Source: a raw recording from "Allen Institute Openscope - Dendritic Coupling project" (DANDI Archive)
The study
The authors image distal apical dendrites and cell bodies of layer 2/3 or layer 5 pyramidal neurons together in awake mice, and ask whether their coupling depends on how well visual input matches predictions. Mice are habituated to Gabor-patch sequences and natural movies, whose patterns are violated in later sessions.

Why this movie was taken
It is one excerpt of many recordings, not chosen for what it shows, from a session without violations. Awake head-fixed male mouse 634402 (Cux2-CreERT2;Camk2a-tTA;Ai93, 105 days), free to run on a wheel; posteromedial visual area. Two-photon GCaMP6f in layer 2/3 pyramidal neurons, brighter when calcium rises. Left: nominal 50 µm, aimed at apical dendrites (may include upper somata). Right: 170 µm, aimed at cell bodies. Contrast is fixed but set separately per panel; bright cells can ghost in the other panel. Blank screen 0 to 9.8 s, then Gabor sequences to 42.6 s (four 0.3 s images, 0.3 s blank, every 1.5 s). Running was mostly near zero, averaging 9 cm/s at about 21 to 23 s and 3 to 5 cm/s at about 30 to 34 s. Motion-corrected and denoised by the authors; 3 raw frames averaged, about 0.27 s per frame, so single Gabor images are barely resolved. Scale not recorded.

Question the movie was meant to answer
Does activity in either plane vary with the visual stimulus or running, and how do the two planes compare?

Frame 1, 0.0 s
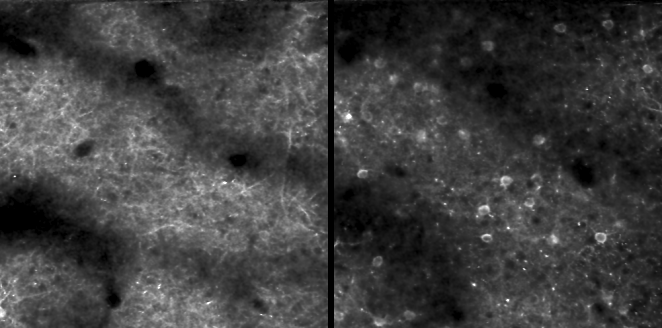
Layer 2/3 pyramidal neurons of posteromedial visual cortex are sampled here at two depths. Their apical dendrites climb into layer 1 and branch into tufts, where long-range feedback inputs are known to arrive, while feedforward and local inputs land largely on basal dendrites and nearer the soma. Spikes open voltage-gated calcium channels and can back-propagate into the tuft; dendrites can also generate local calcium events. GCaMP6f reports either, rising fast and decaying over several hundred milliseconds.

The superficial plane is a dense felt of fine processes with a few longer dendritic segments, probably mixed with labelled axons, so one process can rarely be assigned to one cell. In the deeper plane, somata appear as rings because the indicator stays out of the nucleus, and the puncta among them are probably dendrites and axons cut in cross-section. Blood vessels exclude the indicator and shade the tissue below, so dark bands do not mean silent neurons.

The screen is blank, so this is the baseline against which Gabor sequences and running will be compared. Several somata and short dendritic segments outshine their neighbours, but a single frame cannot separate spontaneous calcium from stronger expression; only change over time will.

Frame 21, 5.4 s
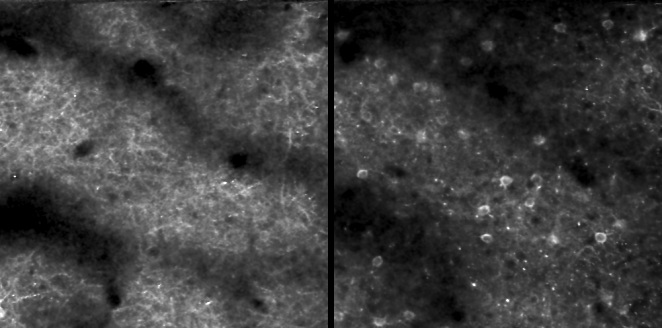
With the screen blank, layer 2/3 neurons fire sparsely and mostly at different times, so these calcium events are spontaneous rather than visually driven. In the deeper plane, a barely visible neuron and its proximal dendrites flare together by 2.4 to 2.7 s, probably from a spike burst. Its dendrites are almost back to rest by 4.3 s while the soma is still well above it, perhaps because the soma's larger volume clears calcium more slowly. The neuron then fires a second, smaller burst: soma and thick dendrite rise again to about 5.1 s and are falling by 5.4 s. A second, distant soma rises with the first burst, and a third flashes near 4.6 s. The cell bright at 0.0 s has gone quiet, whereas most ring-shaped somata barely change, so their brightness mainly reflects resting indicator.

In the superficial plane, one long dendrite flares at 0.3 to 0.5 s and has lost most of the gain by 0.8 s, with no matching deep signal, so a brief spike burst or a regenerative dendritic event is likely. A separate branch cluster brightens from about 1.9 s, so branches are active independently. Processes near the bursting soma's lateral position also brighten at 2.7 to 3.5 s. They could be its tuft receiving back-propagating spikes, but no continuous path links them, and another neuron could supply them.

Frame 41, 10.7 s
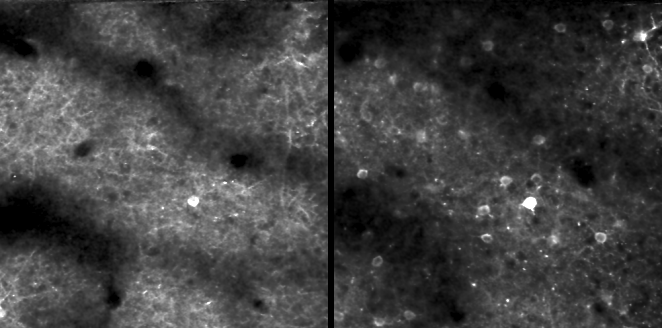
As the blank gives way to Gabor images, two layer 2/3 neurons burst strongly while most somata stay unchanged, so there is no population-wide onset response. The first, a dim ring at 8.8 s, is already brightening at 9.6 s, before or right at the first Gabor image (9.8 s), and climbs to saturation by 10.7 s, as successive spikes would add calcium faster than it clears. A rise that begins this early probably started spontaneously, though temporal smoothing from denoising leaves the order uncertain. The bright spot at its position in the superficial plane is probably its ghost.

The second is the neuron that burst around 2.7 s. It fades to baseline by about 7 s, then its soma and proximal dendrites flare by 10.7 s. Nearby superficial processes brighten again, and because they do not copy the deep cell's shape, ghosting explains them poorly. This repeated pairing strengthens the idea that they are its tuft, though whether spikes or dendritic events came first is unresolved. Since this cell also fired during the blank, one event cannot establish a visual response.

A third, diffuse deep cell shows the opposite timing: it is active through the last part of the blank, from about 7.2 s, and fades as the Gabors start.

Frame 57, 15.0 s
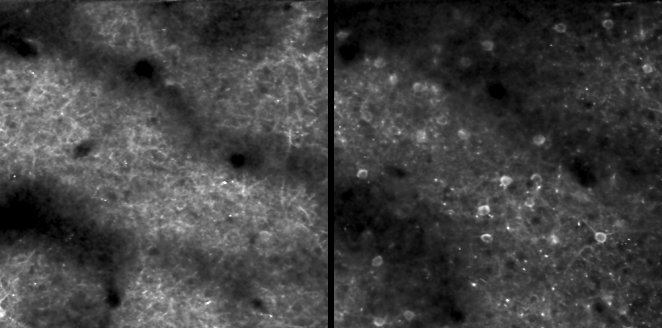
The active set turns over while the Gabor sequences continue: layer 2/3 neurons fire in brief, staggered bursts, not together with each sequence. The brightest cell stops bursting and its calcium clears, returning it from a saturated disc at 10.7 s to a dim ring by 12.8 s. Its neighbour flares at about 11.8 s and is near baseline by 12.8 s. At the same moment a compact body lying against another ring, with a branching dendrite running from it, doubles in brightness and is back near rest by 12.8 s, while the ring itself hardly changes; it is probably a thick dendrite or part of an out-of-plane cell and not that soma. The coincidence may reflect shared input or connection, but one episode cannot show this. A distant soma at the tissue edge then rises by 13.7 s and partly fades.

The neuron with visible dendrites repeats its earlier decay: thin branches dim first, and the soma stays bright to 12.8 s. Its putative tuft fades early too, as expected for thin processes. Elsewhere in the superficial plane a few segments flash near 12.0 s, most without clear deep partners. The spot above the brightest cell fades with it, supporting a ghost.

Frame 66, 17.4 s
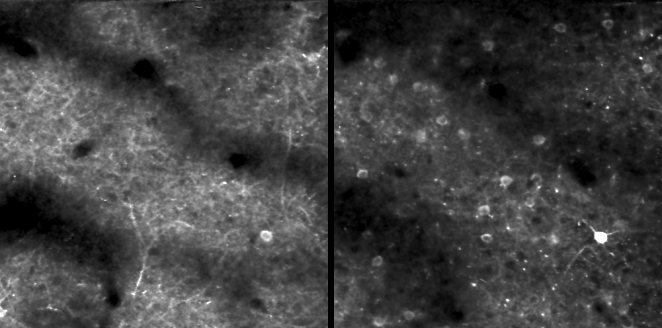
A layer 2/3 neuron bursts in the deeper plane. Its ring is slightly brighter by 16.6 s and saturated by 17.1 to 17.4 s, with proximal dendrites brightening alongside, probably as successive spikes add calcium faster than it clears. The matching superficial ring also strengthens and shows no dendrites, so it is probably a ghost. Its still-dark centre suggests that the filled deep soma reflects saturation, not indicator in the nucleus.

In the superficial plane, a short dendritic segment beside a vessel is active from about 15.5 to 16.1 s and fades by 17.1 s. As it fades, a separate dendrite brightens along its stem and both arms of a fork. This shared rise fits back-propagating spikes or a regenerative dendritic event spreading across the branch point; synaptic input confined to one twig fits less well. No soma near it flares, so its cell body may lie outside the deep plane.

Running was near zero, so locomotion is unlikely to be the cause, and these staggered events show no shared locking to the Gabor sequences.

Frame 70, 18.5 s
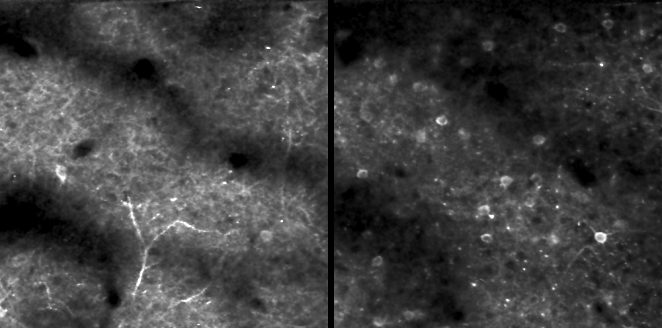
The forked dendrite is still gaining calcium as the deep neuron's burst ends. Stem and both arms brighten in steps to a peak at about 18.2 to 18.5 s, and the longer arm lights further along its length. A rise lasting over a second far outlasts GCaMP6f's onset, so repeated back-propagating spikes or dendritic events probably add up. The base of the stem gains first, reaching half its peak about half a second before most of the fork, but the whole structure then steps up together between 17.7 and 18.2 s. The early lead would fit events entering from the stem, yet a brighter crossing process there could also produce it, and the common step is too fast to show a direction. Other superficial segments brighten by 18.2 to 18.5 s and could belong to the same neuron or to others with shared input.

A soma beside the vessel in the superficial plane appears at about 17.7 s and is bright by 18.2 s. No deep ring matches its position, so it is probably an upper layer 2 neuron, not a ghost. It lit after the fork began rising, with no visible link, so it is unlikely to be the fork's source.

The deep neuron peaks at 17.7 s, then its soma and dendrites dim. Its superficial ring fades in step, supporting a ghost. Another deep soma brightens modestly.

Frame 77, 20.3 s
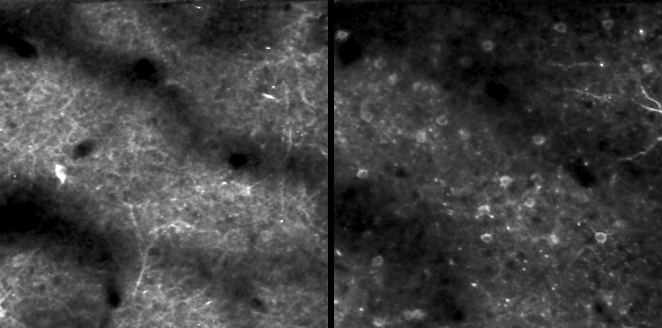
The superficial fork's activity ends as another neuron begins firing, continuing the staggered turnover. Stem and both arms peak by about 18.5 s, fall to roughly half over the next second or so and still hold about a third of the gain at 20.3 s. A decline slower than GCaMP6f's own decay suggests that spikes or dendritic events taper off instead of stopping abruptly. At 20.3 s a different process crossing the longer arm brightens, so that patch of signal no longer reports the fork. Some fainter segments nearby fade.

The layer 2 soma beside the vessel dips slightly near 18.7 s, then climbs through the fork's decline, approaches saturation by about 19.5 s and stays bright. The opposite time courses further weaken it as the fork's source, and prolonged or repeated firing probably sustains its signal.

In the deeper plane, the two active somata dim. At the tissue edge, several branches brighten faintly by 19.8 s and strongly at 20.3 s. They converge just outside the field, so they are probably dendrites of one bursting neuron whose soma is out of view. A short superficial segment flashes above one nearby deep branch, which could be a shared cell or ghosting. Another deep soma appears beside a vessel by 20.1 s.

These rises precede the strong running, so locomotion is not their evident cause, although rising arousal could contribute.

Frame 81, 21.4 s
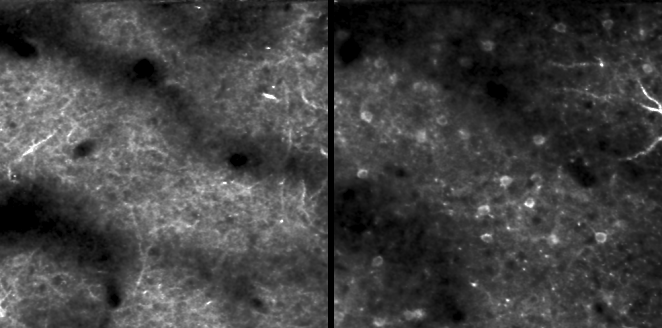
Layer 2/3 activity passes to yet another set of neurons as strong running begins. The felt of unresolved processes is only starting to brighten, by a few percent in both planes, so individual cells still dominate. The layer 2 soma beside the vessel ends its prolonged firing and clears most of its calcium within about a second, and is close to background by 21.4 s. The deep vessel-side soma fades sooner.

The neuron beyond the tissue edge probably keeps bursting, since its thick branches near the presumed soma stay bright while one thinner distal branch dims. The short superficial segment above that branch remains bright, which weakens ghosting as its explanation. Superficial processes nearer the edge do overlie the bright deep branches and may be ghosts.

Two deep somata brighten, one from about 20.9 s and the other at 21.4 s. A straight superficial dendrite brightens progressively over the same period, suggesting accumulating dendritic calcium. It lies laterally close to the first of these somata and could be its apical branch, but no path connects them. These rises begin around running onset, so arousal could contribute, but most somata barely change.

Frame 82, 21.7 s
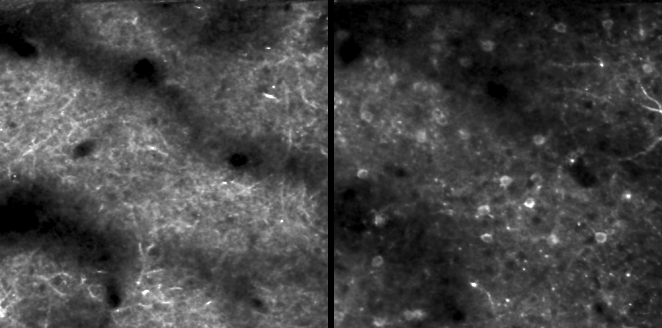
As strong running gets under way, layer 2/3 tissue brightens broadly for the first time in this excerpt: the unresolved processes of both planes gain several percent within about 0.3 s, and the places occupied by most resting somata brighten slightly with them. This is probably calcium in many axons and fine dendrites at once, since neuropil signals in mouse visual cortex are known to rise and fall coherently over at least 200 µm (PMC5519560). Blood-volume changes could contribute. Resting structures keep their relative contrast, which argues against a large depth shift.

On top of this, strong signals change hands. Several superficial branches brighten together in two patches beside the large vessel; they could be one neuron's tuft invaded by back-propagating spikes, or several tufts receiving shared input. A thin deep process brightens beneath one patch and could belong to the same cell, though no path joins them. Elsewhere in the deep plane two roughly soma-sized bodies and one small spot light up together, a coincidence that fits shared input or arousal.

The straight superficial dendrite dims sharply along with the deep soma lateral to it. Having risen together, they now fall together, which strengthens the case that they are one neuron. The other deep soma stays bright. Beyond the tissue edge, the neuron's branches also dim, so its burst is probably ending.

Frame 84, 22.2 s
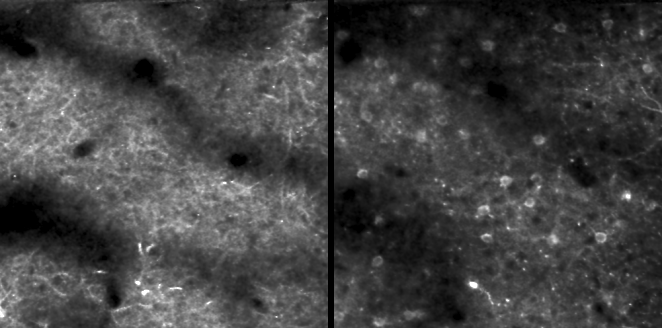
The broad brightening of layer 2/3 peaks: at 21.9 s the unresolved processes of both planes stand about 10% above their level a second earlier, across almost the whole tissue, and half of that is gone by 22.2 s. It falls in the strong-running period, so arousal or movement-related input is a plausible drive, but it is far briefer than a sustained running state, and blood-volume changes could add to it. Because the planes rise together and can leak into each other, it does not show that tufts and somata were driven separately.

One neuron stands out near the large vessel. In the deeper plane, a compact body and its thin tail flare at 21.9 s, while the superficial branches directly above them brighten sharply at the same time. These branches surround the deep body's lateral position without copying its shape, so this is one of the stronger candidates for a deep process and tuft of the same cell, with back-propagating spikes or a tuft-wide calcium event linking them. The compact superficial spot directly above could still be a ghost. By 22.2 s the tail looks beaded and several superficial branches begin to dim, while the deep body, perhaps a thick dendrite, stays bright.

The long dendrites across the vessel fade over the same interval, so the two patches probably belong to different neurons. The edge neuron's branches dim together with the short superficial segment above them, supporting a shared cell. One soma-sized deep body saturates while another deep soma fades. Large events thus stay confined to a few cells, although the weaker rise is widespread.

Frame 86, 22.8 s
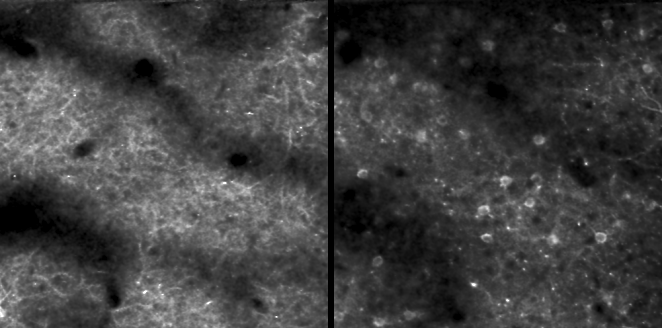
The broad brightening of layer 2/3 is over by 22.8 s, and the neuron beside the large vessel has stopped its burst and is clearing its calcium, leaving few strongly active cells. Its putative tuft branches dim together by 22.5 s and are near background at 22.8 s, so the drive to all of them probably ended at about the same time. This shared decline, like the shared rise, supports one tuft. The thin deep tail also fades quickly, while the compact deep body is still bright at 22.5 s and shrinks to a small spot by 22.8 s. Slower clearance from a larger volume fits, although saturation would also hide the start of its decline.

The soma-sized deep body that had just brightened fades over the same interval, and the edge neuron's branches keep dimming. A short superficial segment across another vessel flashes at 22.8 s without a clear deep partner. Running speed is known only as an average over about two seconds, so whether the broad rise outlasted or matched the stride itself cannot be told; within that period, high average speed did not hold either the background or these bursts up.

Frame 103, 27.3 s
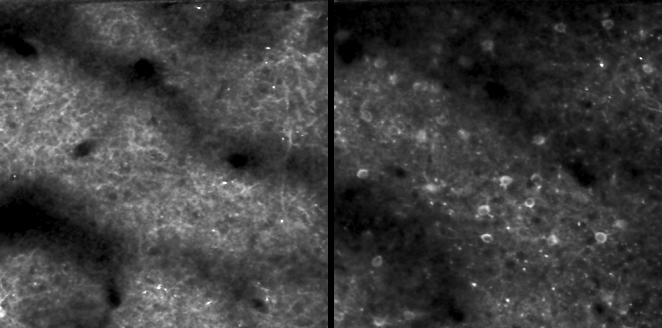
Layer 2/3 neurons keep firing in brief, scattered bursts after the strong running ends at about 23 s, so activity neither collapses with locomotion nor needs it. In the deeper plane, the soma beside the vessel brightens at 23.6 s and is near its resting ring by 24.4 s. At 25.2 s another soma flares strongly and two distant ones brighten more weakly; all three are fading by 25.7 s. That coincidence could reflect shared input, but most rings stay unchanged, so it is not a population response.

In the superficial plane, a dendrite brightens at 25.2 s and fades over the next second without a clear deep partner, so it may belong to a cell outside the deep plane. Other processes light briefly at 26.5 s.

By 27.3 s, compact puncta flash in both planes at mostly different lateral positions; these are probably dendrites or axons in cross-section. A dim deep body and a thin process beside it also brighten, perhaps starting another burst. The edge neuron's branches stay dim.

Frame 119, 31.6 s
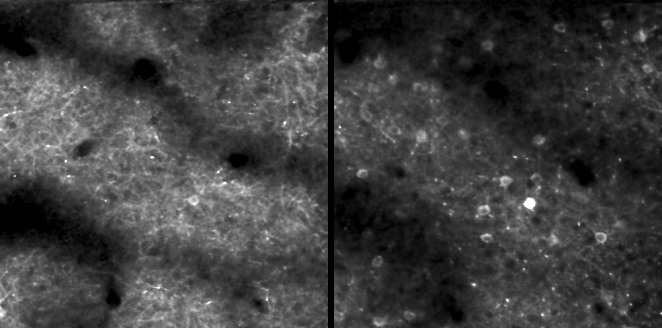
Three deep layer 2/3 neurons burst in overlapping but staggered fashion while most rings stay unchanged, so activity remains sparse. The dim cell that was rising at 27.3 s, also active late in the blank screen, brightens with its thin process to 28.6 s and stays bright to 29.4 s. The process is faint by 30.2 s while the body still glows, again suggesting faster clearance from thin branches.

A second soma saturates with its proximal dendrite by 28.6 s and is near baseline by 30.2 s. A third, the same neuron that burst as the Gabors began, changes from a resting ring to a saturated disc between 28.6 and 29.4 s. It sags slightly near 31.1 s, then brightens again at 31.3 s and is still bright at 31.6 s. GCaMP6f decay alone would not sustain this, so it probably keeps firing and then bursts again. Soma-shaped superficial signals match the second and third cells' positions and are probably ghosts, not tufts.

All three rises precede the slow running at about 30 s, so locomotion did not evidently trigger them. The surrounding felt of processes is at its dimmest near 30.8 s and then recovers. By 31.6 s, separate superficial segments and a distant deep soma brighten during running, perhaps helped by arousal.

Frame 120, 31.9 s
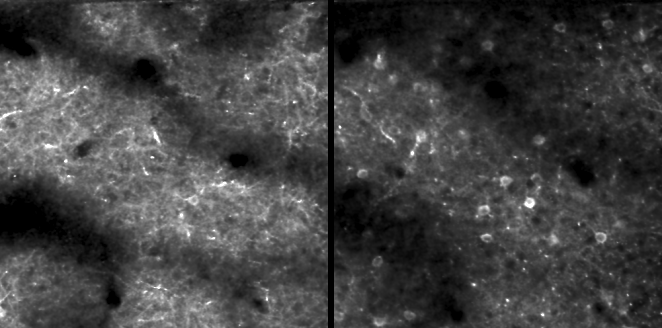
Layer 2/3 dendrites become active in many places at once, the most widespread superficial episode so far, and the unresolved processes of both planes brighten with them: the field gains roughly 10% within about a second from its low near 30.8 s. Many separated superficial segments strengthen together without copying deep shapes, so ghosting explains them poorly. Shared input or arousal during slow running could recruit them, but one rise cannot separate these from the ongoing Gabor sequence.

In the deeper plane, one neuron appears as a whole. A soma that is almost invisible at rest roughly doubles its brightness, and several processes around it rise in the same frame: a beaded, thick one passing beside another ring, fainter ones on the opposite side, and two aligned segments of a long thin process that points back toward it and passes a soma whose ring barely changes. The common timing and radial layout fit a spike burst invading the soma and its dendrites, so the strong signal in the beaded process is probably not a separate local event, although the join is not traced throughout. A soma near the vessel at the upper edge brightens mainly at its short attached process.

Most resting structures keep their contrast, which argues against a large depth shift. Meanwhile the deep soma that had stayed saturated dims, its superficial counterpart fading in step, further supporting a ghost.

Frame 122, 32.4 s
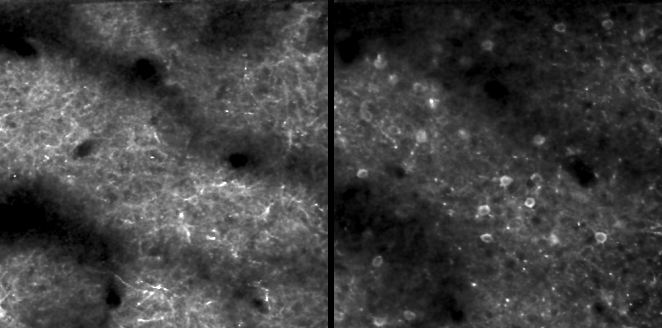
The widespread dendritic rise in layer 2/3 loses about half its extent within half a second, and the broad brightening falls with it, so it was a brief episode and not a lasting state of slow running, which continues. In the deeper plane, the dim soma and the processes around it fall together: the beaded process, the two aligned segments and the opposite branches lose most of their extra calcium by 32.4 s, while the soma is slower. This fits a burst that has ended in one neuron, with thin branches clearing first. The rings that these processes pass return to much the same level, so they are probably bystanders. The previously saturated soma has cleared nearly to a ring.

Many superficial segments fade over the same interval, but the patch beside the lower vessel does the opposite: several branches brighten together and a long thin process emerges beside them. These may be one neuron's tuft gaining calcium, or neighbours sharing input. A compact deep body also flares at 32.1 s, far from that patch. Activity is again passing between small, separate groups.

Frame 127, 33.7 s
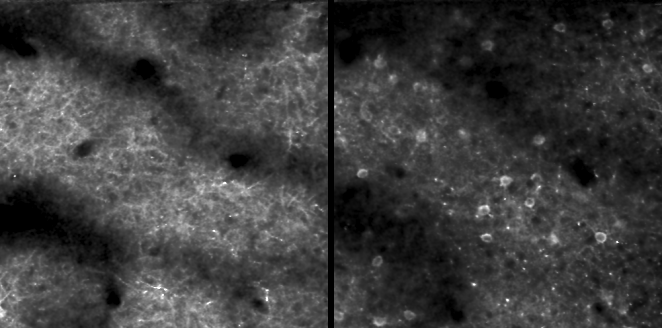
Layer 2/3 activity contracts again while slow running continues, so this level of locomotion does not sustain the earlier dendritic episode. Most remaining superficial segments lose their extra calcium by 32.9 s, and the broad brightening is gone by 33.7 s.

Beside the lower vessel, the patch of branches does not behave as one unit. Its lower branches fade first, while the long thin process stays bright to 32.9 s before dimming and is faint by 33.7 s. This stagger favours neighbouring neurons, or branches of one tuft driven differently, over a single spike burst invading the whole tuft.

In the deeper plane, the compact body that flared at 32.1 s is largely cleared by 32.9 s, and a ring-shaped soma in the central cluster dims. Some cells fire again: the soma at the upper edge has a second, smaller rise at about 33.2 s, and the dim neuron with radiating dendrites a weak one slightly earlier. Between the central ring and its neighbour, a small elongated body flares at 33.2 s and is nearly gone by 33.7 s, probably a thick dendrite or the edge of a cell after a brief burst. A superficial signal directly above rises and falls with it. It looks somewhat branched, but such close overlap means ghosting cannot be excluded.

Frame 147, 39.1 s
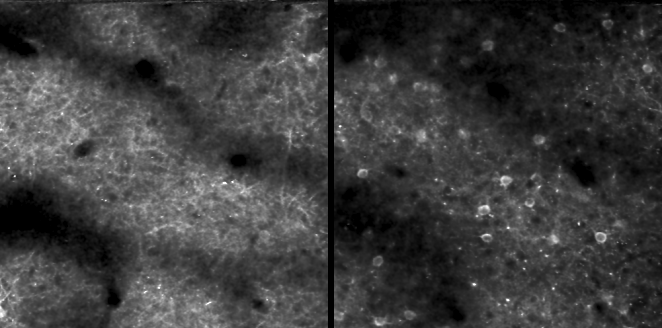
Layer 2/3 activity stays sparse after slow running ends: one neuron in the central deep cluster fires a strong, brief burst while neighbouring somata barely change. It is the same neuron that burst around Gabor onset and stayed bright near 30 s, so it is among the most active cells here. It is a resting ring at 35.6 s, flares at 36.1 s, is saturated along with short stubs of proximal dendrite by 36.4 s, more than half cleared by 37.2 s and a ring again by 38.3 s. That decline fits firing that stopped soon after the peak, with calcium then pumped out, unlike its prolonged activity near 30 s. A compact superficial signal at the same lateral position appears with it and is gone by 37.2 s. It is soma-shaped and unbranched, so probably a ghost, and it gives no evidence of tuft activation.

In the superficial plane, branches beside the lower vessel lose most of their calcium by 35.6 s, leaving mainly puncta. A small spot near the upper vessel flashes at 35.6 to 36.4 s, perhaps a dendrite in cross-section. Gabor sequences continue throughout, so this isolated burst shows neither population-wide stimulus locking nor a need for locomotion.

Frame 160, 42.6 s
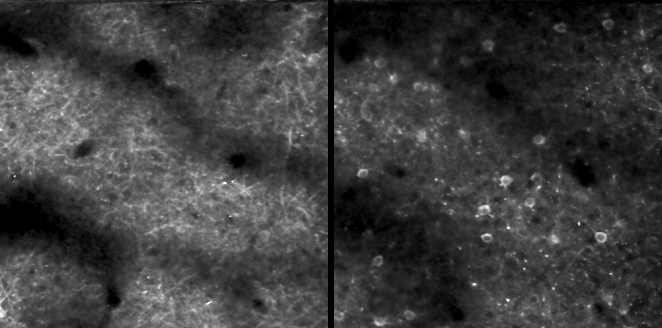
One superficial dendrite carries the only strong calcium event here, while the deep layer 2/3 somata stay near their resting rings. It is the same process that flared at 0.3 to 0.5 s under the blank screen, with the same shape, so its activity does not require Gabors; it crosses the forked dendrite's longer arm but follows a different path. Faintly visible at 39.1 s, it flares along most of its visible length at 40.4 to 40.7 s and is near baseline by 41.2 s. That quick return suggests a brief spike burst or a single regenerative dendritic event, cleared rapidly from a thin process, rather than sustained drive.

No matching deep signal appears, so this is not a ghost, and the resting soma just beneath it gives no sign of being its source. Its cell body could lie outside the deep plane, or the event could be local to the dendrite. At the tissue edge, a thin deep process brightens modestly by 42.6 s.

Across the excerpt, strong events stayed sparse and staggered in both planes, with no locking of either plane to the 1.5 s Gabor cycle. Two brief, weak but widespread brightenings fell within the two running periods; their link to running would need many repeats to test.

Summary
Layer 2/3 pyramidal neurons combine inputs across basal and apical dendrites. Spikes can back-propagate into the tuft, and dendrites can also generate local calcium events; GCaMP6f reports both. Here strong events were sparse and kept changing hands. During the blank screen, a few neurons fired spontaneously, including one with visible dendrites near 2.7 s that burst again at 10.7 s. During Gabor sequences, a deep neuron saturated at 17.4 s while a forked superficial dendrite gained calcium until about 18.5 s. An upper layer 2 soma then stayed active for nearly three seconds. Around strong running, dendrites of a neuron beyond the tissue edge were active, and a deep process flared with superficial branches at 21.9 to 22.2 s. At that moment the unresolved processes of both planes also brightened by about 10%, and a similar broad rise at 31.9 s came with many superficial dendrites; both were brief. One central neuron burst three times (10.7, about 30 and 36.4 s), and one superficial dendrite flared at 0.5 s and again at 40.7 s. Thin branches usually cleared first, probably because of their high surface-to-volume ratio. Most somata stayed near their resting rings.

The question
Partly. Activity varied in both planes, but no locking to the 1.5 s Gabor cycle appeared in the field average or in most local patches of either plane. Cells fired during the blank (2.7 s), and only two somata flared near Gabor onset (10.7 s): one had already burst and the other began rising at about 9.6 s, at or just before onset. Running coincided with the two sharpest broad brightenings (21.9 and 31.9 s), each fading within about one to two seconds. This is suggestive only: slower rises of about half the size occurred without running (about 16 and 26 s), and in recordings from other mice the background followed running in one but not in another that ran much faster. Neuropil calcium is the likeliest source, though blood-volume changes could contribute. The background of the two planes rose and fell together, which shared input or crosstalk could explain. Individual events sometimes coincided across planes (10.7, 22.2 s) but often did not (17.4, 40.7 s); soma-shaped superficial signals were probably ghosts. One excerpt, at 0.27 s per frame, cannot exclude modest stimulus or running effects.

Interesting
1. Superficial branches and a compact deep process near the large vessel rose together at 21.9 s, above a deep spot still present at 42.6 s. This may be one apical trunk and its tuft. Confidence is moderate, because ghosting could contribute and many processes brightened at that moment. Tracing the process in a z-stack, with crosstalk subtracted, would test it.

2. The forked dendrite gained calcium along its stem and both arms for over a second (steeply from about 17 s to 18.5 s), with no identified source soma. Repeated back-propagating spikes or dendritic events could add up. A second process crossing one arm flared alone at 0.5 and 40.7 s, so neighbouring dendrites can act independently. I am confident of the shared rise, not of its cause. Faster imaging of sparsely labelled cells with somatic recording would separate these.

3. At 31.9 s, a deep soma nearly invisible at rest rose with processes radiating from it, while many superficial dendrites and the background of both planes brightened. The deep neuron was probably a spike burst invading its dendrites (moderate confidence); the wider recruitment may reflect arousal (low confidence). Averaging many running onsets with and without Gabors, with pupil size and a calcium-insensitive marker to exclude movement and blood-volume effects, would test this.

